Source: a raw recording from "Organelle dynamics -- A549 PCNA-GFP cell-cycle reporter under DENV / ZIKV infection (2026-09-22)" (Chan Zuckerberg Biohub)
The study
A549 human lung adenocarcinoma cells, endogenously tagged with PCNA-GFP, were left uninfected or infected with dengue or Zika virus at MOI 5 and filmed live on a light-sheet and label-free microscope. The collection records organelle and cell-cycle behaviour under infection, with 28 fields per condition, one well each.

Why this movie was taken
It is one of the dengue fields (MOI 5; 70,000 cells seeded per well), not chosen for what it shows, so it may be uneventful. Left panel: PCNA-GFP in white, a reporter of DNA replication foci (S phase). Right panel: label-free phase of the same field, one plane. No channel reports which cells are infected. 91 frames, 30 min apart, from 3 h to 48 h after infection; infection precedes the first frame. 0.227 µm per pixel. Fluorescence is a projection that may not span the cells' whole depth, shown at fixed contrast with gamma 0.55; the brightest parts can saturate. Bleaching, drift and focus are uncorrected. Fields of one well can overlap and are not independent replicates.

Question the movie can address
How do the PCNA signal, cell division and cell appearance behave over time in a dengue-exposed culture, and do they change?

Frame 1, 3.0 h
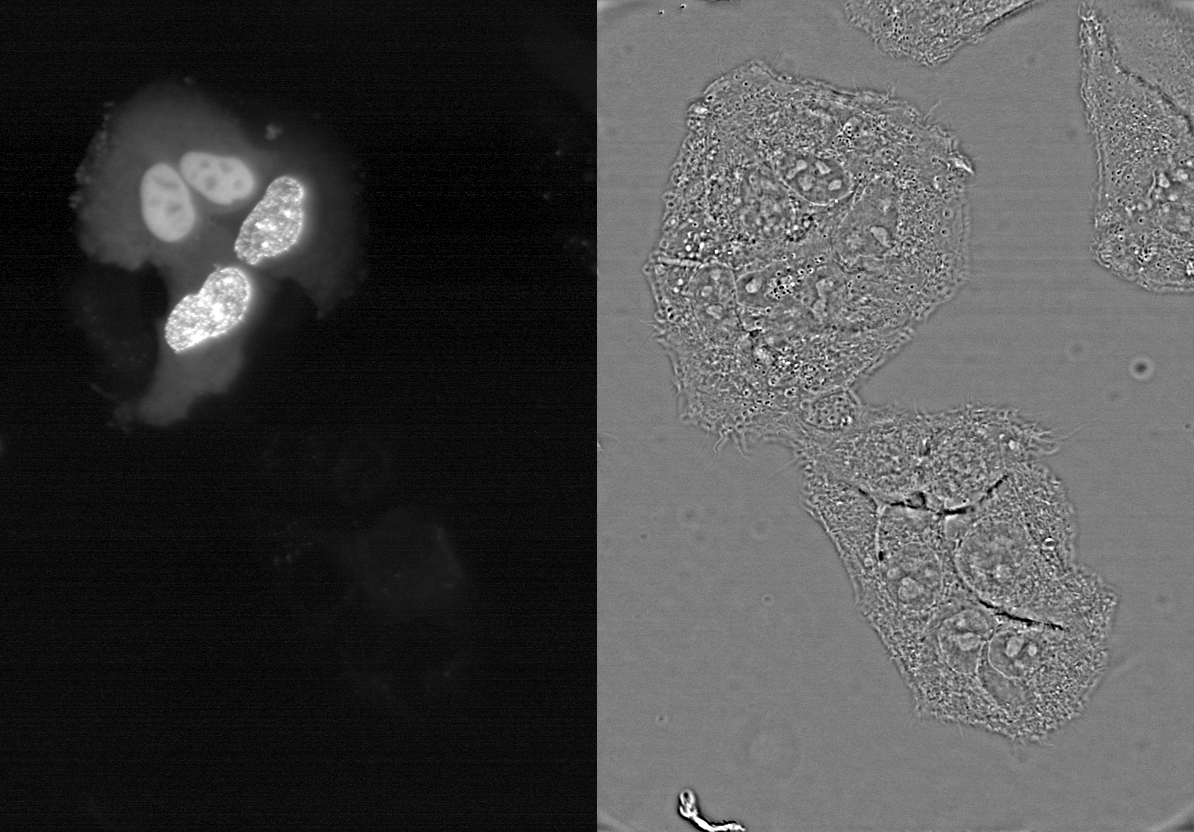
These A549 lung epithelial cells are growing as two small, spread islands with free space around them, and at least some are at different points of the cell cycle. PCNA is the sliding clamp that holds DNA polymerase on its template. It is diffuse in the nucleus outside S phase and gathers into foci where DNA is being copied. In the upper island, two nuclei are packed with PCNA foci, including some larger clusters, so those cells are in S phase, probably past its earliest part. Two neighbouring nuclei hold smooth PCNA that spares the nucleoli, which fits G1 or G2; they could be sisters or share one cytoplasm.

The lower island has almost no PCNA-GFP although its nuclei and nucleoli are plain in phase, so those cells probably lack the tag or express very little. Their cycle can be followed only by shape and division.

Dengue is an RNA virus that replicates on remodelled ER membranes, and in other work its early hours are spent on entry and first translation. At 3 h the cells are flat, with intact borders, granular cytoplasm and no rounding or blebbing. Nothing here identifies which are infected; the film tests whether replication, division and survival later change.

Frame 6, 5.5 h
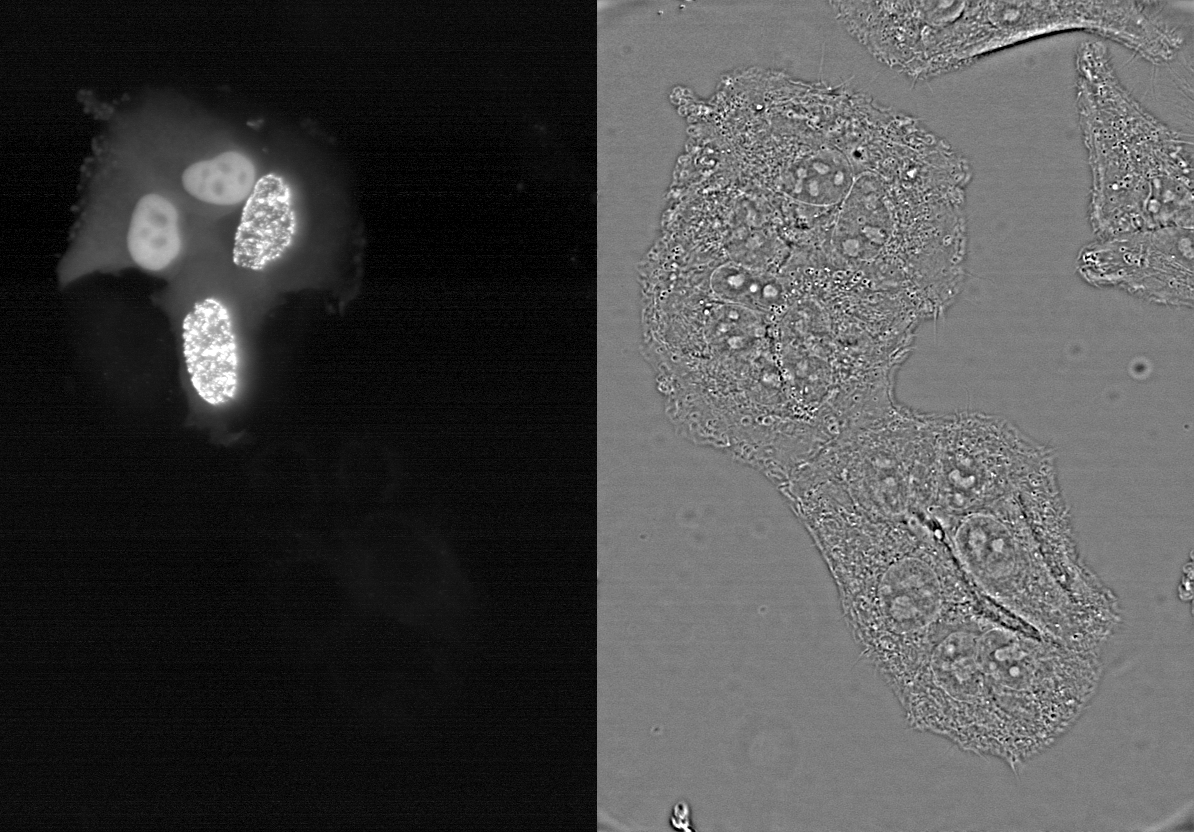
The two replicating cells are still copying DNA, and the lower one is probably moving further through S phase. Its nucleus rounds out from a bent, pinched form into a smooth oval as it shifts toward the island's free end, while its PCNA goes from a dense crowd to coarser, more separate foci. That fits clamps moving from many early forks to clustered, later-replicating chromatin, though saturation blurs the finest pattern. The other S-phase nucleus keeps its foci with no clear direction of change. The two smooth nuclei gain none, so they stay outside S phase.

The islands' shared neck becomes broader and smoother, and the dark clefts in the lower island are redrawn as cells slide and remake contacts. PCNA-dim nuclei also sit beside the bright ones, so weak tagging is not confined to the lower island.

No cell divides, rounds up or dies. Replication continues in this exposed culture at 5.5 h, but which cells are infected is unknown.

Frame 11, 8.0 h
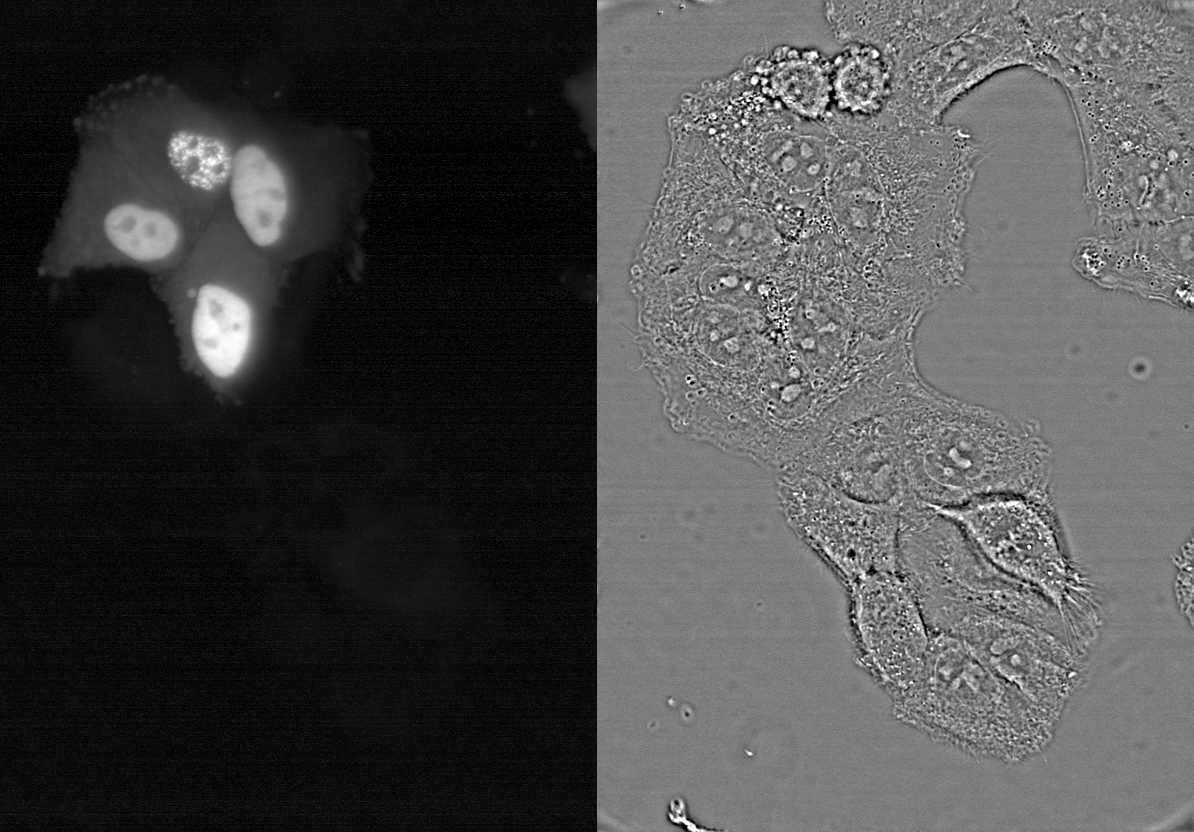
Two cells finish copying their DNA and a third begins. In both old S-phase nuclei the PCNA foci become fewer and coarser, then vanish within one 30-min step, first in the right-hand nucleus (by 7.0 h) and then in the lower one (by 7.5 h). The clamps have probably come off after the last late-replicating chromatin, leaving smooth PCNA around the nucleoli as the cells enter G2. The upper smooth nucleus fills with foci at 7.5 h, so it was in G1. Its smooth neighbour does not follow, which argues against a shared cytoplasm.

PCNA-dim cells are dividing too. One at the upper island's edge is round at 7.5 h and a pair of blebbing rounded cells at 8.0 h, probably daughters, since blebbing is common around cytokinesis; respreading would exclude death. In the lower island, one cell thickens into a spindle and then appears as two joined bodies, probably another division. Another cell contracts, trailing retraction fibres, perhaps approaching mitosis.

The exposed culture is still cycling at 8 h.

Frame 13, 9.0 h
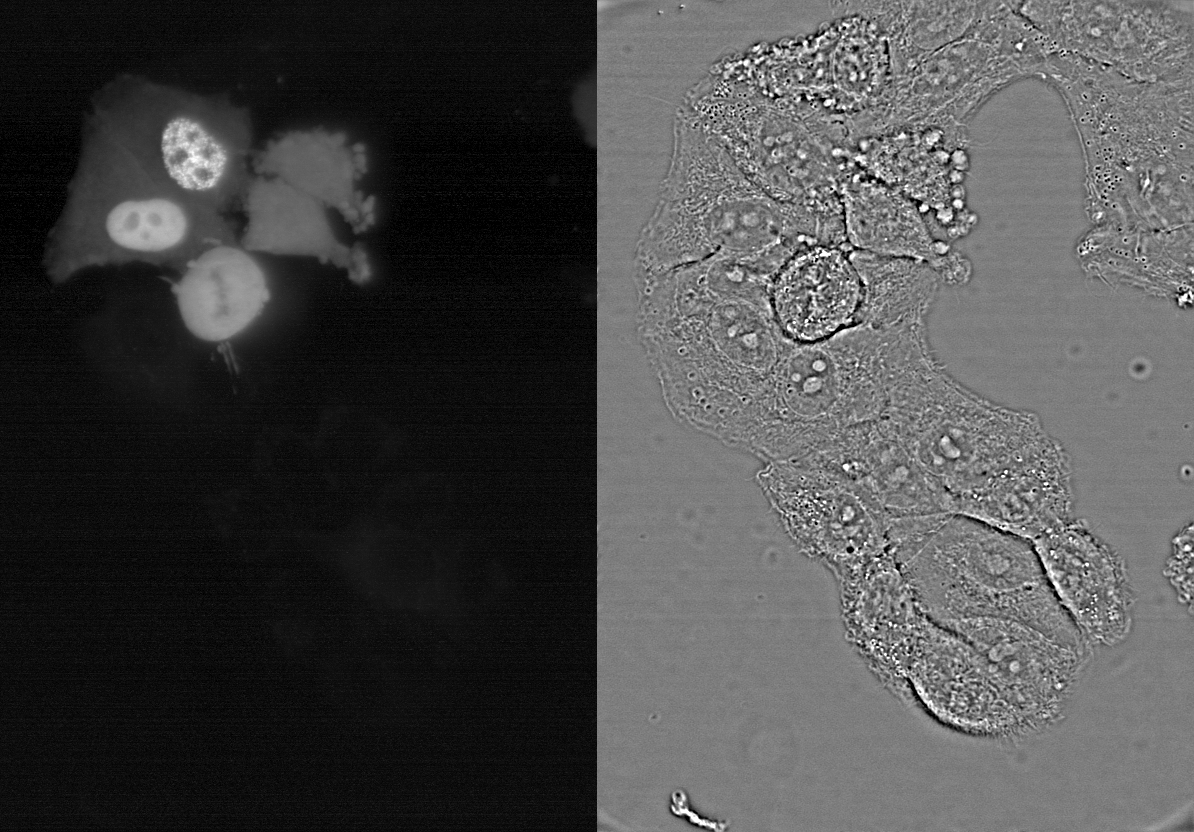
The two cells that stopped replicating now enter mitosis in the order in which they finished, confirming that their smooth PCNA marked G2. The right-hand cell is round by 8.5 h and split into two daughters by 9.0 h; the lower cell keeps an intact nucleus at 8.5 h, then rounds up with a metaphase plate at 9.0 h. Nuclear envelope breakdown releases PCNA throughout each cell, so its dimming is mainly dilution, and the condensed chromosomes stand out as a dark bar. Retraction fibres remain where the lower cell was spread. PCNA still fills the new daughters evenly, so their nuclei have probably not yet reimported it.

The third cell's nucleus enlarges and its foci grow denser as S phase continues; its smooth neighbour stays outside S phase.

The PCNA-dim pair at the upper edge is flattening, favouring division over death. The contracted cell below gives way to two bodies, probably daughters, though no metaphase was caught. Exposure has not blocked mitosis here by 9 h.

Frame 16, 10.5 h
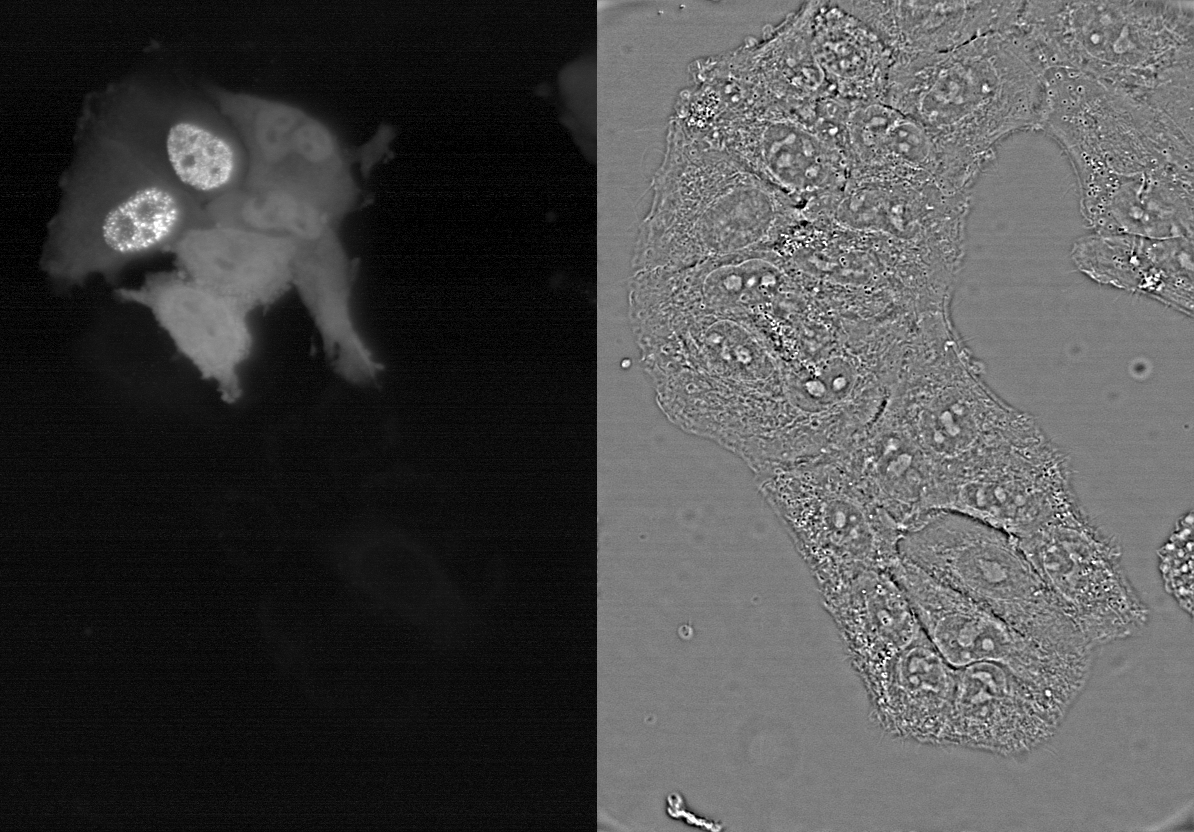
The second mitosis ends normally: the metaphase cell has split into two daughters by 9.5 h, which flatten with nucleoli and nuclear outlines reappearing. The first pair, a step ahead, shows faint nuclei from 9.5 h, and one daughter sends a long protrusion along the free edge by 10.5 h. In all four, PCNA is still only slightly higher in the nucleus than in the cytoplasm, well below the older nuclei, so the clamp is probably returning slowly in early G1. None has foci.

The smooth neighbour fills with PCNA foci in one step at 10.5 h. It was therefore in G1 all along and enters S phase about 3 h after the cell above it, whose foci stay dense and become finer.

PCNA-dim rounded cells in both islands flatten, and two nucleolated nuclei are now clear at the lower tip, supporting division over death. At 10.5 h this exposed culture still passes G1/S and completes mitosis.

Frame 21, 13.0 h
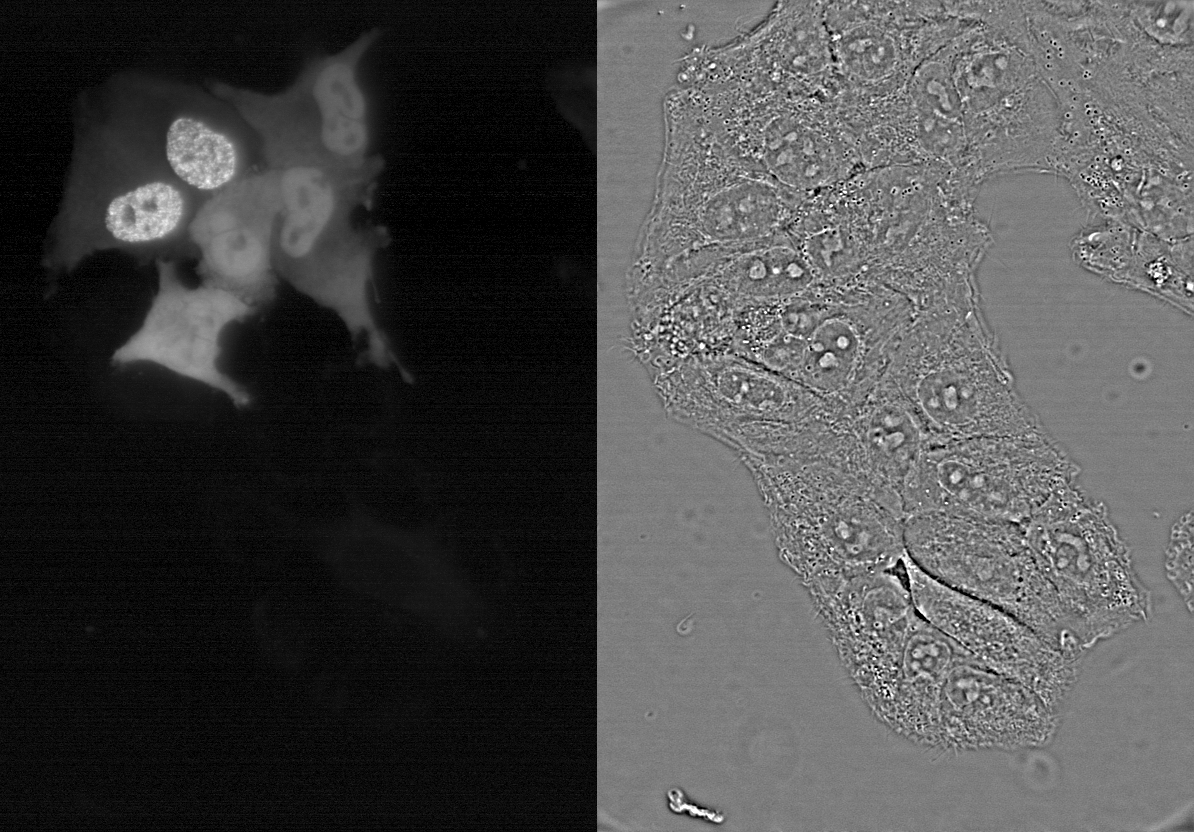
The four new daughters are settling into G1 by rebuilding nuclear PCNA, at different rates. In the first pair and in one daughter of the second, nuclei now stand out from the cytoplasm with dark nucleoli and no foci. The least spread daughter still has almost equal PCNA in both, perhaps because import lags or because its thicker cytoplasm adds signal in projection.

The two replicating cells remain in S phase. The later starter's coarse, bright foci become finer and more evenly spread, approaching the pattern of the cell about 3 h ahead, so both seem to follow the same program. Neither shows the few large foci that preceded S-phase exit earlier.

A weakly tagged cell at the island's left edge rounds up by 11.5 h. By 12.0 h two bodies lie there, one flattening with a nucleus and one still granular at 13.0 h, so probably unequal respreading after division, though early death of the granular one is not excluded. Another cell is rounded at the upper border at 12.0 h. Cycling therefore persists at 13 h, with no definite death.

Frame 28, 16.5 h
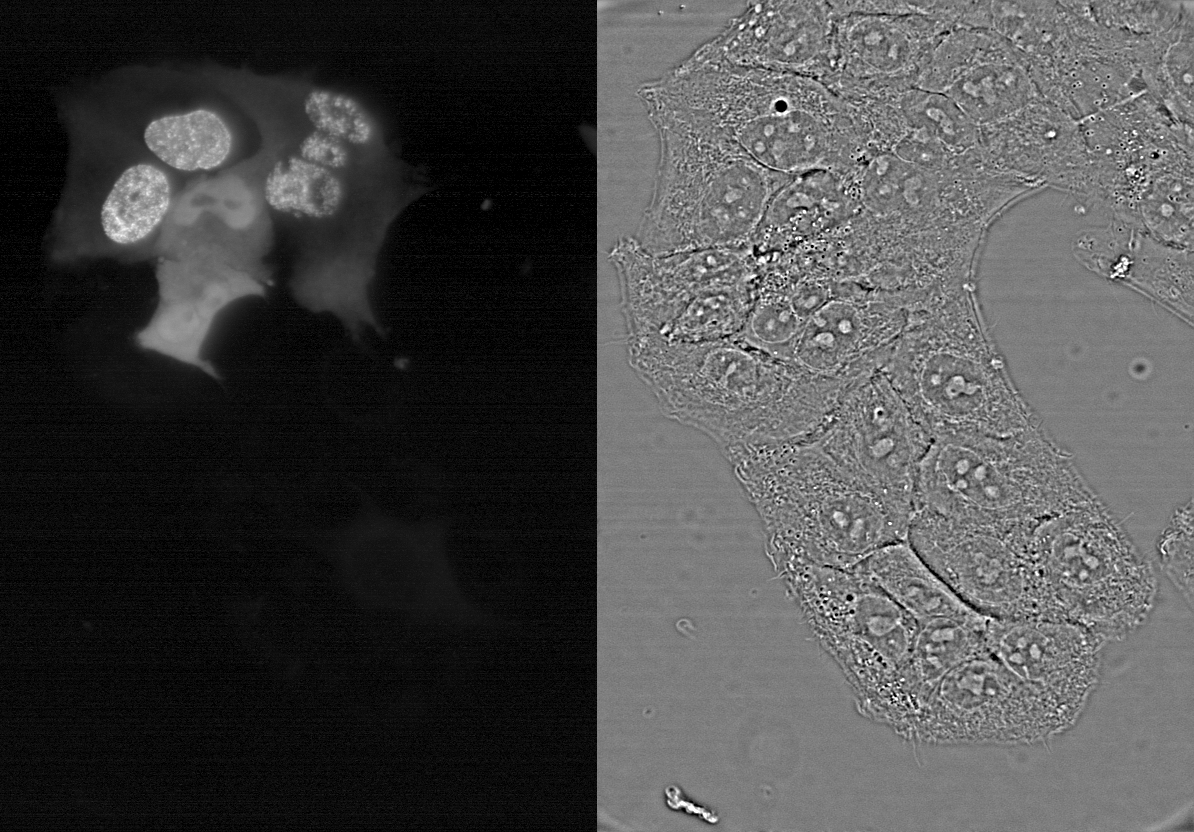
The first-dividing cell's two daughters start a new round of DNA replication. The lower daughter's nucleus fills with PCNA foci at 14.0 h and its sister's has them by 15.0 h, about 5 to 6 h after division, so their G1 was short. The sister's nucleus pinches into a large and a small lobe; both gain foci together, suggesting one nucleus or shared cytoplasm.

The second pair lags. One daughter's ring-shaped nucleus opens into a curved bar, still smooth, while the other keeps PCNA almost even between nucleus and cytoplasm.

The two older replicating cells remain in S phase, the upper one with a finer, more even pattern. A round dark body near its nucleus is probably a fluid-filled vacuole and cannot be tied to infection.

PCNA-dim cells also divide: a rounded pair appears in the lower island at 13.5 h and is spreading by 14.0 h. Another cell thickens into a spindle at 15.5 h, probably in mitosis, though its daughters are unclear. No clear death is seen.

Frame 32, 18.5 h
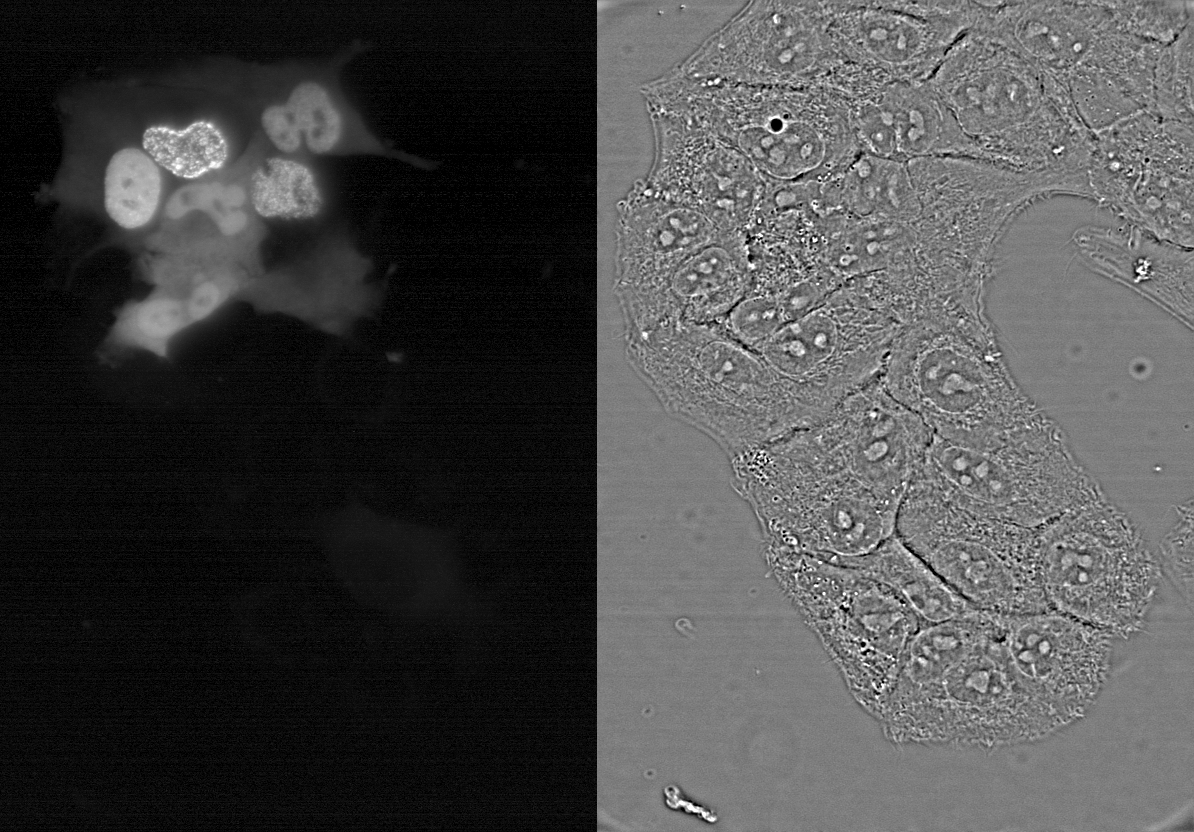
Two cells lose their PCNA foci, but not in the order they gained them. The later of the two older starters still has dense foci at 17.5 h and smooth PCNA around clear nucleoli at 18.0 h, about 7.5 h after entry, so it is probably in G2. The earlier starter continues past 11 h, its foci gathering at the nuclear rim as its outline indents. That suggests mid-S copying of peripheral chromatin and means S-phase lengths differ, weakening the earlier idea of a shared timetable.

The bilobed daughter's foci fade from 17.0 h and are gone by 18.5 h, only about 3.5 h after they appeared. This is short for complete replication; stalling or early fork loss is possible, and later mitosis would argue against it. Its lobes now look joined, favouring one nucleus. Its sister keeps foci.

The second pair remains without foci. The lagging daughter now shows two unequal nuclear profiles slightly above cytoplasm, so import is resuming, perhaps into a lobed or divided nucleus. No clear division or death occurs, and no change can be assigned to dengue.

